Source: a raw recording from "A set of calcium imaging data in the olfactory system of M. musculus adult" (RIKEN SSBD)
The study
In vivo two-photon GCaMP imaging at several stages of the adult mouse olfactory system, comparing activity under different nasal airflows and during odors at several dilutions.

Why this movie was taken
It is one trial of a series pairing guaiacol or acetophenone with periodic or continuous airflow. Here the labels indicate acetophenone 1:100 with periodic airflow, one artificial sniff per 0.6 s. The signal is thought to come from mitral/tufted cells, probably their dendrites in glomeruli (inferred); the GCaMP variant is not recorded. Both panels show the same 509 x 24 µm strip. Top: gray fluorescence. Bottom: dF/F against the mean of 47-52 s; black no change, red +30%, yellow +80%, white +150% or more, blue -25%, cyan -50%. The excerpt covers 47.0-68.8 s of a 76 s recording, 0.106 s per frame, each the mean of 3 scans. Stimulus times are not recorded; odor onset near 54 s is inferred from other signals in the series. Motion and bleaching are uncorrected, and the 4 µm blur of the dF/F panel hides fine detail. The trial was not chosen for its content and may be uneventful.

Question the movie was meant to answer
Does fluorescence in this strip change around the odor period or with the sniff rhythm, and if so where, when and in which direction?

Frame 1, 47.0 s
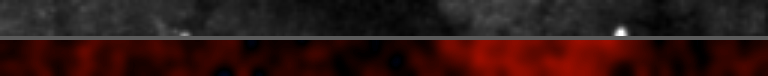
The strip most likely crosses several glomeruli of the olfactory bulb, where axons of sensory neurons sharing one receptor excite the apical dendrites of mitral and tufted cells, while periglomerular and other interneurons restrain them. GCaMP brightens when calcium enters those dendrites during synaptic drive and spiking, so it reports activity with a lag. In other work, olfactory sensory neurons also respond to air pressure [PMC8007577], so even odorless air can drive the bulb at the sniff rhythm. Here one artificial sniff arrives every 0.6 s, about six frames, and acetophenone probably follows near 54 s. The trial asks whether odor adds to, reshapes or suppresses any airflow-locked activity.

The bulb is already active before the presumed odor. One patch of neuropil about 120 µm wide, the size of a large glomerulus, sits roughly 15% above its own 47–52 s mean, while tissue on either side is only about 3-7% above. Its edge matches a step in resting fluorescence next to a dim gap, which suggests a glomerular boundary, and the unevenness argues against a global brightness shift. It could be the peak of an airflow-driven cycle or spontaneous activity; one frame cannot tell. The compact bright spot at its far border may be a cell body or debris-like autofluorescence.

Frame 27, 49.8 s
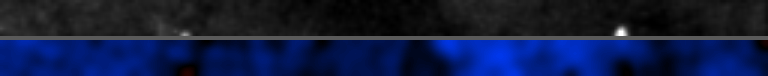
The bulb is cycling before the presumed odor, most likely driven by the airflow itself. The strongest patch of neuropil falls from about 15% above its mean to about 15% below it within 0.3 s, is high again at 48.8 s and sits roughly 18% below at 49.8 s. Between these it completes one cycle per sniff, with lows at 47.3, 48.0, 48.6, 49.1 and 49.8 s, so the rhythm follows the 0.6 s pulse without a miss. Each air pulse probably excites pressure-sensitive sensory axons and thus mitral/tufted dendrites; calcium is then cleared between pulses.

The activity is not confined to the patch: weaker swings span the strip, and they rise and fall almost together. The glomerulus beyond the dim gap is a little later in some cycles, for instance still about 7% above its mean at 48.4 s when the patch is back at its own, too small a difference to show that glomeruli are tuned to different sniff phases. Tissue moving through focus with the pulse could mimic a shared swing, though the compact spots barely change, which favors calcium.

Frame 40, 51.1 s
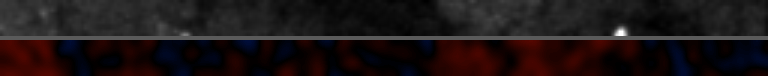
The bulb keeps cycling before the presumed odor, with no sustained trend. Neuropil across the strip dips together at 49.8, 50.4 and 50.9 s and recovers between dips, one cycle per 0.6 s sniff. The strong glomerular patch swings most: about 18% below its mean at 49.8 s, about 15% above at 50.1 and again at 50.7 s, and about 6% above and still rising at 51.1 s.

Shared troughs argue against glomeruli tuned to different phases, although peaks differ in size: at 50.7 s one neighbouring stretch stays near its mean while the strong patch is high. Each fall, about 30% of resting fluorescence over 0.2-0.3 s, is quick but within reach of a fast indicator: GCaMP6f is reported to decay in about 150 ms and to follow sniffs in mitral and tufted cells [PMC7378796], though the variant used here is unknown. Airflow-driven dendritic calcium can therefore account for the cycle. Pulse-linked axial tissue movement could still contribute; the steadiness of the compact spots argues against a global brightness change.

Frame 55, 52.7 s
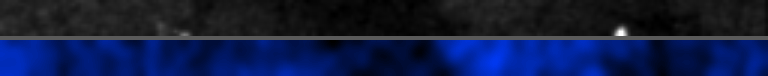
The bulb's activity is still locked to the airflow, with swings of unchanged size. The strong glomerular patch peaks about 16% above its mean at 51.9 s, falls to about 16% below at 52.2 s, rises again at 52.4-52.5 s and dips to about 18% below at 52.7 s, no deeper than at 49.8 s. The 0.6 s rhythm has now held over about nine sniffs without slipping, which random spontaneous activity would not produce. Probably each air pulse excites mechanosensitive sensory axons and so mitral/tufted dendrites.

Neuropil across the strip joins in. The dim gap beside the patch seems to change least, but an unsubtracted detector offset shrinks fractional changes most where resting fluorescence is low, so this says little about how many labelled dendrites it holds. Shared timing leaves no need for phase-tuned glomeruli. Glomerular borders do not visibly shift sideways; axial movement in step with the pulse would keep the same rhythm and cannot be excluded. Another trough before the presumed odor is not evidence of suppression.

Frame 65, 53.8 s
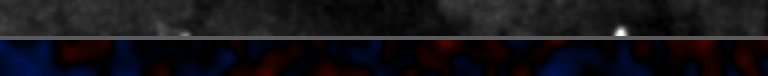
The bulb goes through two more airflow-locked cycles, with no sign yet of an odor response. The strong glomerular patch climbs from its trough to about 15% above its mean at 53.0 s, drops to about 16% below at 53.4 s, is about 15% above again at 53.7 s and is near its mean at 53.8 s. With the high at 52.4-52.5 s, these peaks lie one sniff apart. The dip at 52.7 s was therefore an ordinary trough, not the start of suppression.

At 53.5 s one neighbouring stretch has already recovered just above its mean, while the strong patch and the tissue beyond it are still 5-8% below. One frame of lead in one cycle is thin evidence for different sniff timing, because the regions otherwise keep step. The regular, repeatable rise and fall fits calcium entering the dendrites with each pulse and clearing before the next, though a contribution from axial movement remains possible.

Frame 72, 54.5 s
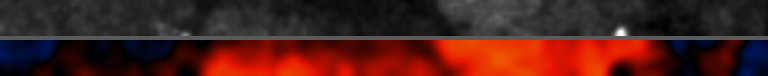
The mitral/tufted dendrites probably give their first odor response here, close to the inferred onset. The airflow cycle runs first: neuropil dips together at 53.9-54.0 s, rises about 10% above its mean in the strong patch at 54.2 s and dips again at 54.4 s. Then, within a single 0.1 s frame, the strong glomerular patch jumps to about 30-40% above its mean, twice any earlier peak, and the adjoining stretch rises about 15-25%.

The location is the stronger evidence. Neuropil beyond both outer borders stays near or below its mean, although it shared most earlier swings. A glomerulus-like border that follows a step in resting fluorescence suggests that sensory axons carrying acetophenone-sensitive receptors drive these dendrites selectively; whole-field movement explains this poorly. The dim gap also brightens, so it probably holds labelled dendrites too, unless scattered light contributes. One frame cannot show whether the response lasts or repeats with each sniff.

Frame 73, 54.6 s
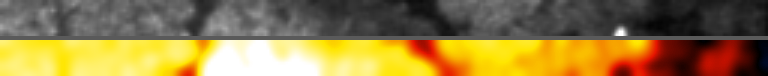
Odor drive now recruits several glomeruli at once, a strong, widespread response in their mitral/tufted dendrites. Within one frame, the stretch adjoining the strong patch leaps from about 15-25% to about 100% in its half nearer the patch and nearly 150% above its mean, the display ceiling, in its farther half. Neuropil beyond it, flat or slightly low a frame ago, reaches roughly 90-110%, while the original patch rises only to about 60-80%. Beyond the compact spot, tissue averages about 10% above its mean.

This corrects my last note: the quiet outer border on one side reflected later onset, not lack of odor sensitivity. Acetophenone at 1:100 probably activates many receptor types, with glomeruli differing in latency and strength, as in other work. The rise occurs between the 54.4 s trough and the peak expected near 54.8 s, so it may ride on the same air pulse. Movement could add to it, but no earlier swing was this large. Two narrow seams lag, at roughly 45% and 70%, as expected if fewer labelled dendrites lie between glomeruli.

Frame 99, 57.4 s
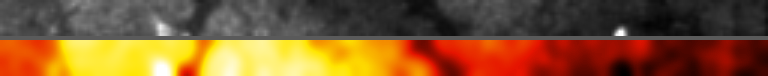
The odor response persists and is paced by each sniff. After a first burst that lasts about 0.3 s near the display ceiling, the mitral/tufted dendrites pulse every 0.6 s: the strong patch peaks at about 80-90% at 55.3, 55.9, 56.5 and 57.2 s. Comparable sniff phases look alike, as at 54.6 and 56.4 s for the stretch nearest the patch. Glomeruli differ in timing: at 55.0, 55.6 and 57.4 s the patch has sunk to about 30-50%, while the glomerulus two away still holds about 80-105%, and that glomerulus falls to about 45% at 56.9 s while the patch has not passed its next peak. Receptor affinity or local inhibition could set the lag; uniform movement explains it poorly.

The outermost neuropil reaches the display ceiling on the first sniff, then peaks at only about 60-80% on each later one, and tissue beyond the compact spot falls from about 45% to 20%. Receptor adaptation or lateral inhibition could explain this.

A roughly 10 µm body beside one seam becomes distinct by 55.0 s and stays bright at the 56.9 s trough, probably a labelled juxtaglomerular or external tufted cell. The older compact spot barely changes, favouring autofluorescence.

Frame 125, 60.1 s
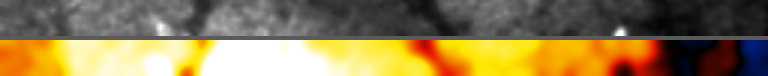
The odor response has settled into a repeating, sniff-locked cycle in the mitral/tufted dendrites. Frames three sniffs apart nearly match (57.4 and 59.2 s, 58.3 and 60.1 s), and the strong patch peaks at about 75-80% on every sniff, so drive is steady, with little adaptation in this glomerulus over this interval. The glomerulus next to it reaches the display ceiling on each sniff, for example at 57.8, 58.3 and 60.1 s, and retains about 65-75% at its troughs, suggesting that each sniff adds calcium before the last has cleared.

Timing does differ between glomeruli. The strong patch is already near its 80% high at 58.3 and 60.1 s, when tissue beyond the compact spot is near its mean; that tissue is about 10% above at 57.4 and 59.2 s, as the patch declines, a lag of about 0.1 s. Probably weaker or later sensory drive, or lateral inhibition, delays it; uniform movement would not, though movement may still add to the swings.

The outermost neuropil peaks at about 65-75% on each sniff, never regaining its first response, which supports lasting adaptation or inhibition there.

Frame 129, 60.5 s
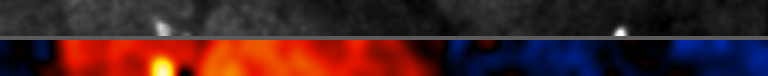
The mitral/tufted dendrites run through the falling half of one sniff cycle: calcium clears between air pulses, and no new odor response appears. The glomeruli turn over in sequence. The strong patch is already falling at 60.2 s, when the glomerulus containing the bright juxtaglomerular body reaches its peak, and tissue beyond the compact spot crests weakly at 60.2-60.3 s. This supports lags of about 0.1 s between glomeruli, probably from differences in receptor drive or local inhibition.

By 60.5 s the strong patch has dropped from about 80% above its mean at 60.1 s to about 5% below. That is lower than its troughs of about 10-15% above during the odor, but shallower than its pre-odor troughs, so it is not evidence of odor suppression. The two neighbouring glomeruli stay about 30-40% above, consistent with stronger drive and leftover calcium, though the nearer one is already below the 65-75% floor of its previous troughs.

The juxtaglomerular body outlasts surrounding neuropil, at about 110% above its mean; somata probably clear calcium more slowly than thin dendrites.

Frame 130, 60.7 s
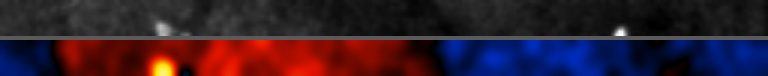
The mitral/tufted dendrites keep losing calcium when a new air pulse should be lifting them again. The two responsive glomeruli decline together, the one holding the juxtaglomerular body from about 33% to 18% above its mean and its neighbour from about 40% to 25%. The strong patch sinks from about 5% to 12% below its mean and has not rebounded, although it was high at 60.1 s, one sniff earlier. The outermost neuropil also sinks slightly.

My last note's simple falling half-cycle is therefore incomplete: the expected rise is late, weak or absent. Odor may be ending about 6 s after its apparent onset, but odorless pulses alone should still drive the cycle, so a delayed pulse, a valve switch or local inhibition could contribute. One missed peak cannot separate these.

The juxtaglomerular body stays about 90% above its mean, consistent with slower somatic calcium clearance and hard to reconcile with uniform dimming.

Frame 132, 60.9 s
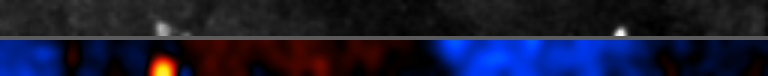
The mitral/tufted dendrites still receive no visible new drive, and their calcium continues to run down. The glomerulus nearest the strong patch fades from about 14% to 5% above its mean, and the one holding the juxtaglomerular body from about 10% to near its mean. This smooth exponential decline, with a time constant near 0.2 s, looks like calcium clearance plus GCaMP decay, and is fast enough to empty the dendrites between ordinary air pulses.

The strong patch sinks to about 20% below its mean, slightly past its deepest pre-odor trough, 0.8 s after its last high. The peak expected near 60.7 s was therefore missed rather than slightly late, probably through a paused or weakened air pulse as odor ends. Active inhibition is possible but not required: the 47-52 s mean already includes airflow-driven activity, so losing that drive alone would pull the patch below it.

Tissue beyond the compact spot edges back toward its mean, so the dimming is not uniform. The juxtaglomerular body remains about 75% above its mean, again suggesting slower somatic clearance.

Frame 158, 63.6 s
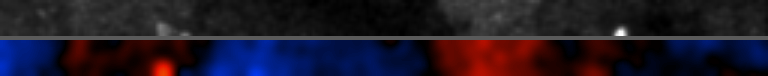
Drive returns to the mitral/tufted dendrites pulse by pulse after one fully missed sniff. The strong patch bottoms near 28% below its mean at 61.2 s. At 61.4 s, two sniffs after its last odor peak, tissue beyond the compact spot rises to about 9% above its mean and the outermost neuropil also lifts, much as in a pre-odor cycle, so air pulses have probably resumed. The patch answers this pulse weakly, only to 16% below, then peaks at about 31%, 48% and 59% above at 62.0, 62.6 and 63.2 s, beyond its pre-odor peaks of about 15-18%. It is 16% above at 63.6 s, already rising again.

This staircase looks like gain building within one glomerulus, by release from inhibition or facilitation, rather than a single odor-off burst. The neighbouring glomerulus, strongest during odor, stays 5-14% below its mean, perhaps from receptor adaptation or lateral inhibition. Whole-field movement explains that contrast poorly.

The glomerulus holding the juxtaglomerular body cycles between its mean and about 20% above. That body fades from about 65% to 30% over the interval, slow enough that continued firing may supplement slow clearance.

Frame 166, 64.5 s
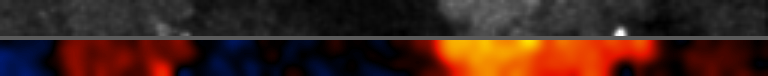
The mitral/tufted dendrites keep pulsing at the sniff rhythm, with the strong patch at about twice its gain before odor. It reaches about 60% above its mean at 63.7-63.8 s, runs down to its mean by 64.1 s and is back near 65% at 64.4 s, with its core near 80%. With the 63.2 s high, that makes three peaks one sniff apart, each slightly larger than the last.

Because the peaks grow rather than fade, a rebound in rested axons is unlikely, since its first response should be the largest; lingering odor, reduced inhibition or facilitation are better guesses. The glomerulus strongest during odor stays below its mean, almost reaching it at 64.4-64.5 s, consistent with lasting adaptation or lateral inhibition. The glomerulus holding the juxtaglomerular body swings between its mean and about 17% above, about as widely as before odor.

Glomeruli now rise and fall together, without the earlier clear lags. Movement may contribute to that shared rhythm, but hardly to the patch's sharply bounded excess.

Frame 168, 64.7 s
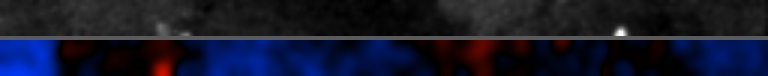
The mitral/tufted dendrites complete the falling half of another sniff cycle, losing calcium as the air pulse passes. The strong patch drops from about 55% above its mean to about 30% and then to roughly its mean, 0.3 s after its last high. Its previous cycle fell at a similar phase, so this continues the resumed rhythm rather than ending the high-gain state.

Every neuropil region declines, but unequally: from its peak the patch loses over a third of its fluorescence, while the two glomeruli most active during odor lose only about a tenth. A uniform brightness change cannot explain that, and the fall is no faster than calcium clearance seen when pulses were missing. The juxtaglomerular body stays near 20% above its mean as its surroundings dim, again fitting slower somatic clearance.

The patch also falls as two parts, with the half nearer the compact spot lower until both reach the mean. A step in resting fluorescence lies near that division, so I may have treated two glomeruli, or subcompartments of one, as a single unit.

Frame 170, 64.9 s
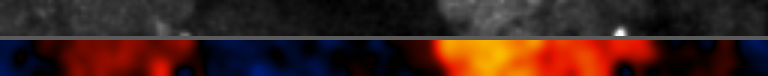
The mitral/tufted dendrites receive the next air pulse, and calcium rises again in the strong patch on schedule, about one sniff after its 64.4 s high. The half away from the compact spot is about 10% above its mean at 64.8 s, then jumps within a frame to about 55%, with its core near 65%. The half nearer the spot goes from its mean to about 35% over the same frame. The two halves take off together but differ in gain, which strengthens the suggestion of two glomeruli or subcompartments, probably with different receptor drive or local inhibition.

The high-gain state therefore carries into a sixth strong pulse since 62.0 s without fading. The glomerulus holding the juxtaglomerular body climbs only to about 15%, while its neighbour, strongest during odor, recovers but stays slightly below its mean, consistent with lasting adaptation or inhibition. Texture in the patch brightens largely in place, favouring calcium entry over sideways movement; axial movement could still add to the jump.

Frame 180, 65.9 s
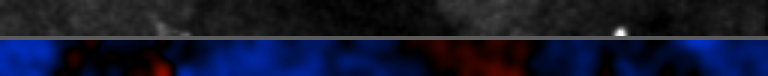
The mitral/tufted dendrites complete the sixth strong pulse and take up calcium on a seventh, so the strong patch's high-gain state has not faded. The half away from the compact spot peaks near 70% above its mean at 65.0 s, falls to about 20% at 65.2 s and its mean by 65.3 s, peaks near 65% at 65.5-65.6 s and is close to its mean by 65.9 s, much like its 64.7 s trough.

At 65.4 s both halves are rising, the nearer one from a lower trough and more weakly, and it peaks at only about 45-50%. A steady difference in gain, rather than timing, supports two glomeruli or subcompartments with different drive or inhibition.

The glomerulus strongest during odor edges just above its mean at 65.0-65.1 s, then dips to about 10% below at 65.9 s. It is therefore still driven by airflow rather than silenced, at a level slightly lower than before odor, which fits adaptation or lateral inhibition. Nearly all neuropil falls together after each pulse, as expected when a shared drive stops; axial movement could add to this.

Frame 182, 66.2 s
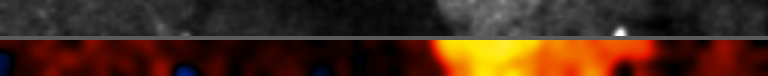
The mitral/tufted dendrites respond to another resumed air pulse, the eighth strong one, and the strong patch's high-gain state still shows no fading. Calcium rises over two frames: the half away from the compact spot reaches about 45% above its mean at 66.1 s and 73% at 66.2 s, one sniff after its last high, with its core near 85%. The nearer half reaches about 25%, then 48%. Both halves climb in the same frames, so their consistently different gain is the evidence for two glomeruli or subcompartments.

Neuropil elsewhere recovers only from its trough to about 5-10% above its mean, the size of an ordinary pre-odor peak. The glomerulus holding the juxtaglomerular body leads slightly, while its neighbour, strongest during odor, is still low at 66.1 s and barely exceeds its mean at 66.2 s. That again fits weaker, perhaps later drive through adaptation or lateral inhibition. Movement may contribute to the shared recovery, but hardly to the patch's large, sharply bordered excess.

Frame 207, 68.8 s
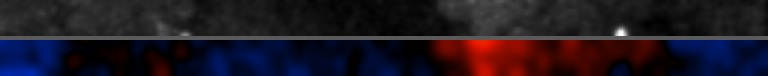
The mitral/tufted dendrites keep pulsing with the airflow, and the high-gain state in the strong patch has settled into a stable cycle. The half away from the compact spot peaks at about 65-75% above its mean on every sniff from 66.2 to 68.6 s and falls to about 5% between them, so states three sniffs apart nearly match. Five seconds after the 63.2 s peak there is no clear fading, which makes cleared-but-lingering odor less likely; altered local inhibition or lasting facilitation of this glomerulus's input are better guesses.

The half nearer the compact spot keeps the rhythm at lower gain, about 45-50% at peak and just below its mean at trough, again suggesting a separate glomerulus or subcompartment. Neuropil elsewhere swings about as widely as before odor, between roughly 5-15% above its mean and 10-18% below. That contrast weakens my suggestion of stronger airflow, which should lift many glomeruli. Bleaching could lower the surrounding neuropil, and axial movement may deepen the shared troughs. The juxtaglomerular body is now only about 5-20% above its mean and moves with the sniff, so its odor-evoked excess has nearly gone.

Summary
The strip probably crosses several olfactory bulb glomeruli, where sensory axons excite mitral/tufted dendrites, local interneurons restrain them, and GCaMP reports dendritic calcium. From 47 to 54.4 s most neuropil rose and fell with every 0.6 s sniff, strongest in one patch (about ±15-18%), so air pulses alone probably drive the bulb. At 54.5 s the patch and its neighbour exceeded that range, and by 54.6 s several glomeruli responded, the strongest reaching the display ceiling of 150%. Until 60.2 s the response repeated with each sniff, about ten in all, with glomeruli differing in strength and timing. The peak due at 60.7 s was missing and calcium ran down to 20-28% below the mean in the patch. Pulsing returned weakly at 61.4 s. The patch then climbed in steps, about 31% at 62.0 s, 48% at 62.6 s and 59% at 63.2 s, to 65-73% from 64.4 s, about as high as during odor and unfaded at 68.6 s. The glomerulus strongest during odor stayed near or below its mean. Altered inhibition or lasting facilitation could explain this; adaptation may hold the neighbour down.

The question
Largely answered for direction and timing. Fluorescence rises across most of the strip from 54.5–54.6 s, far beyond any earlier swing, and falls by 60.5–60.9 s. It also follows the sniff rhythm before odor, during it and afterward. In the series, two trials with continuous airflow (guaiacol) show no 0.6 s rhythm before or after odor, so the rhythm needs pulsed air. Troughs of 15-18% occur before odor and about 28% near 61.2-61.7 s, when a pulse had been missed, so they do not establish odor suppression. Stimulus times are unrecorded, so neither the odor link nor the cause of the missed pulse is certain. Falls between pulses are no faster than the decay seen when a pulse was missed (time constant about 0.2 s), so they need no movement, but axial movement in step with the pulses is not excluded. A second acetophenone trial at the same place matches the onset, the missed pulse, the lags and the later stepwise growth.

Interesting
1. The strong patch pulses higher after odor than before (65–73% against about 15%, from 64.4 s), building over several sniffs, while other glomeruli keep their pre-odor swing. This could be facilitation, reduced inhibition or lingering odor. It also follows guaiacol with pulsed air (about 45-65%) but not guaiacol with continuous air, which argues against lingering odor alone. I am sure of the contrast, unsure of the cause. Test: recorded valves and odor concentration, air-only controls with an odorless valve switch, and presynaptic imaging or GABA-receptor block.

2. Glomeruli peak up to about 0.1–0.15 s apart during odor (the patch first, two others about 0.07 s later, the tissue beyond the compact spot last), which could encode odor identity in sniff phase. Fairly sure: the lags average over about seven sniffs and repeat in a second trial, while before and after odor they are under 0.04 s. Test: faster, motion-corrected imaging across dilutions.

3. A roughly 10 µm body, distinct by 55.0 s, stays bright as surrounding neuropil falls (about 75% above its mean at 60.9 s), drops to about 30% by 63.6 s and 20% by 64.7 s. It is probably a juxtaglomerular or external tufted cell with slow somatic calcium clearance or continued firing. Quite sure it outlasts the neuropil, unsure of its identity. Test: targeted patch recording with cell-type markers.

